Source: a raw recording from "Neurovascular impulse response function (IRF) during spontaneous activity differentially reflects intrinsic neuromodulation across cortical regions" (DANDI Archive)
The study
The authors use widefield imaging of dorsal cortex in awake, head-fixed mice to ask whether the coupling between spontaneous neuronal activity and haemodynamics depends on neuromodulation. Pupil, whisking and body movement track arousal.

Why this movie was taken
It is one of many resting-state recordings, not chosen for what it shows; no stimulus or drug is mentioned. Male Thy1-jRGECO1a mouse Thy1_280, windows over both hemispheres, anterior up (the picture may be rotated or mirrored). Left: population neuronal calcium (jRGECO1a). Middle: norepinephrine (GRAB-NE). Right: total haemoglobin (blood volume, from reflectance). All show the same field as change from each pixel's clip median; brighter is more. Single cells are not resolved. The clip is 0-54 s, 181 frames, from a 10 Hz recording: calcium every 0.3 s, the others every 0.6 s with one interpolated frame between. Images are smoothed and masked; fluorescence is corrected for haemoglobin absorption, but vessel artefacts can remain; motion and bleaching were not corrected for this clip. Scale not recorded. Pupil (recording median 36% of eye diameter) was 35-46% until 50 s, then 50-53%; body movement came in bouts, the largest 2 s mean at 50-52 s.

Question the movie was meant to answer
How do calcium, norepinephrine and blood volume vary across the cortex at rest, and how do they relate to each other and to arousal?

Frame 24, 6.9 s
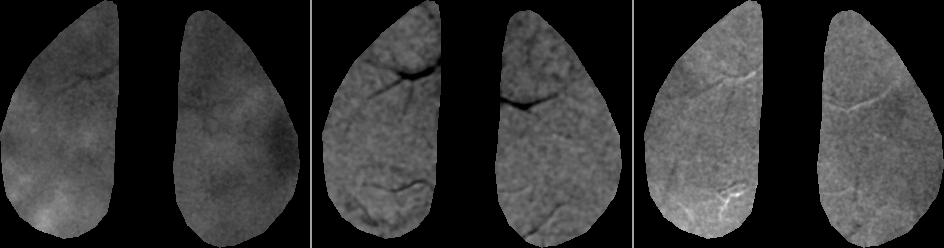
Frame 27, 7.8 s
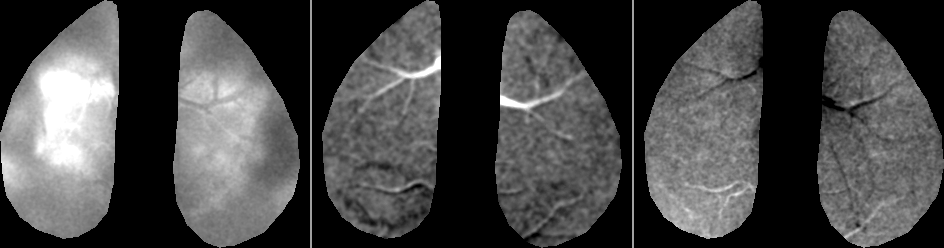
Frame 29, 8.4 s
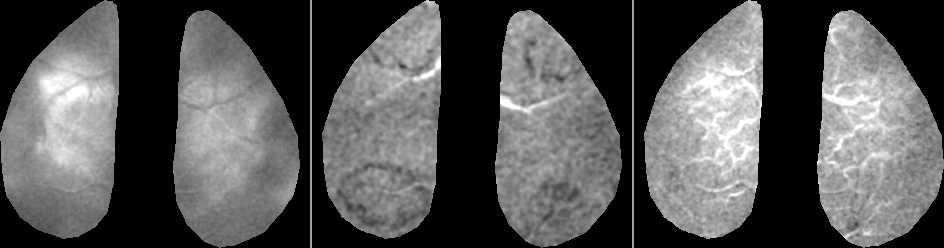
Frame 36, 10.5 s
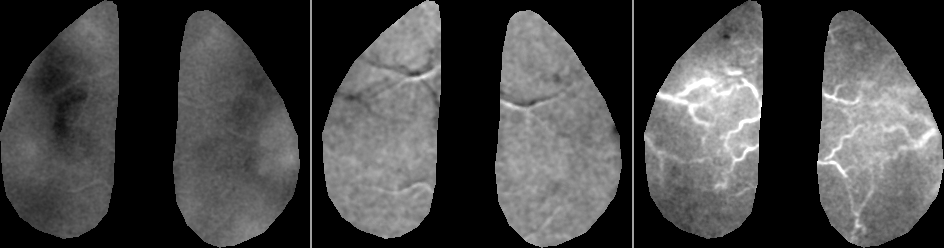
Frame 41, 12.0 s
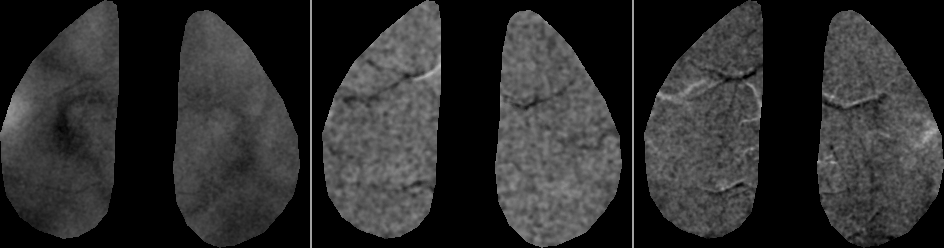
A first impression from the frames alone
Vessel filling starts in fine central branches, then shifts to feeding trunks, which stay filled longest. Frames: at 8.4 s the brightest left segments are fine branches over the tissue that just fired. At 9.0 s a joined network is bright. By 10.5-10.8 s many central branches have faded, while the anterolateral trunk at the lateral edge and the medial-edge trunks are brightest. At 12.0-12.3 s only these trunks remain, and by 13.8 s they are gone. On the right, a lateral-margin trunk is conspicuous at 10.5-10.8 s but not at 8.4 s. Established: dilation can spread upstream along endothelium and muscle from active tissue to feeding arteries. Inference: the order fits retrograde conducted dilation followed by slower recovery of large arterioles. The notes raised conduction and slow fading but not this branch-to-trunk order.

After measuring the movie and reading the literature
Brain surface vessels fill later at lateral edge
In one spontaneous burst of brain activity in one mouse, blood volume rose about half a second to one and a half seconds later at the side edges of the cortex than over its centre, but nearby tissue was just as late, and other bursts did not clearly repeat the delay, so signals travelling along vessels are not shown.

What counts against the idea comes first. A late rise of blood volume in lateral trunks was clear in 2 of 7 usable trunk-events, both in a single burst in one mouse. Tissue beside those trunks was equally late, so the delay is not shown to belong to the vessel. Tests that would establish a signal running up an artery - oxygenation, diameter, full-rate data, blocking conduction - cannot be run here.

What is seen is real in this burst. A winding network, distinct from large vessels that flicker with motion, brightened over the active centre. With whole-field fluctuation removed, the centre was half filled at about 8.3 s. Filling then moved outward: 8.9-9.0 s at the left edge and 9.6-9.7 s at the right. The lateral delay survives every choice of reference and, on the right, full recovery of clipped values. Edge trunks faded last, at 12.2-12.4 s against 10.8-11.35 s centrally.

Two parts of the first description fail. Trunks on the midline side rose with the branches, so this is not branches-then-trunks in general. The right lateral trunk was shifted, not filled for longer, and whether the left one was prolonged depends on the reference.

Could processing make it? Haemoglobin was sampled every 0.6 s, with exact averages between, so this cannot create an outward shift of 1.3 s, but it leaves the smaller left lag about one sample wide. Clipping exaggerates what looks 'last filled', and a whole-field dip at 9.0 s makes left timing hinge on its subtraction. The excerpt was not chosen for this, but the burst was picked because the order was visible.

Why late? Dilation spreading upstream from active tissue is possible. So is the second calcium burst at 9.0 s, with weak, prolonged activity under the right trunk, or a slower lateral tissue response. A weak calcium model predicts earlier, smaller lateral filling, but also underestimates the centre. I cannot choose between these.

Late fading is somewhat more repeatable: 4 of 7 lateral and 4 of 8 medial trunk-events. In the same mouse's other recording the left lateral trunk faded earlier, not later. Two other mice gave no consistent order.

Upstream spread of total haemoglobin along surface arteries is published for stimulated awake mice, and order varies between arbours. The source abstract is silent; its paper could not be opened. What remains is one spontaneous example, cause untested.

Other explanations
1. Second, bilateral calcium burst (rise at 9.0 s) drives lateral filling. For: right trunk half-rises 0.6 s after it; local calcium there stays +1.1 to +1.7% to 10.8 s; without the reference the left trunk also does not rise between 8.4 and 9.0 s (1.9, 1.9 uM) and jumps to 3.9 at 9.6. Against: with the reference, the left trunk has risen 2.7 uM by 9.0 s, so the left case hinges on that subtraction. About 35%.
2. Weaker or slower local tissue response at the sides. For: tissue equally late; lateral calcium weaker than central. Against: left lateral calcium is below baseline from 9.9 s while the trunk fades at 11.2-12.3 s; calcium returns at 12.0-12.3 s, too late for the fade's start but possibly lengthening its tail. About 20%.
3. Clipping, display threshold and reference choice. Explain 'last visible' partly and decide whether the left trunk is prolonged; they do not remove the right delay. About 15% for late fading, 5% for right onset.
4. Veins draining late. Veins lag as well. Against: winding trees joining over the active area, unlike the motion-flickering large vessels. Not excluded; about 10%.
5. Travelling vasomotion wave along the middle cerebral artery. Here locked to a large calcium burst; rhythm untested. About 8%.
6. Norepinephrine constriction. GRAB rises by about 10 s; spatial relation to vessels not measured. About 5%.
These overlap and need not sum to one.

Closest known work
Nearest: PMC7481125 (opened): in awake mice, sensory stimulation makes total haemoglobin and dilation move from arteriole to upstream pial artery, about 1.6 mm/s. Same: awake mouse, HbT by reflectance, branch to upstream vessel. Differs: stimulus-evoked, replicated, diameters measured. Left as new here: only a spontaneous, bilateral example, from one event, without proof of vessel conduction.
PMC8270975 (opened): onset order in mouse cortex varies between arbours; some pial vessels dilate as early as penetrating ones. Fits medial trunks and the poor repeat.
PMC6286957 (opened): rat pial dilation reduced from 7.0 to 3.2% by a gap-junction blocker; reports Chen 2014's distal-to-proximal dilation.
PMC12715225 (opened): vasomotion travels along rat middle cerebral artery branches (lag 0.95 s), anaesthetised.
PMC7935492 (opened): capillary TRPA1 starts retrograde dilation.
Chen 2011 and 2014 (PMC3018836, PMC4309064): could not be opened.

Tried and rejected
Measurements against the first reading: off-vessel tissue equally late; medial trunks not late; lateral lag only 2 of 7 trunk-events. Per trunk-event (without/with pole reference): 32-37 s L -0.06/+0.53, R -0.33/+1.57, so sign depends on reference; 46-50 s L +0.12/+0.20, under one sample; 769 L -0.16/-0.07, R 0.00/+0.21. Late fading under both references: lateral 4 of 7 (this burst L and R, 46-50 s L, 769 R), medial 4 of 8. In the excluded 14-20 s burst lateral trunks rose little (0.8, 1.3 uM) and faded earlier than the centre.
Rejected methods: uncorrected per-pixel half-rise (dip at 9.0 s moves some right central pixels to 9.07 s); calcium correlations in a check (panel misaligned by 10 px, fixed); automated medians with few lateral pixels. My earlier use of the left trunk's 8.90 s half-rise as evidence against the second burst is withdrawn as decisive: it depends on the reference and on a clipped peak.

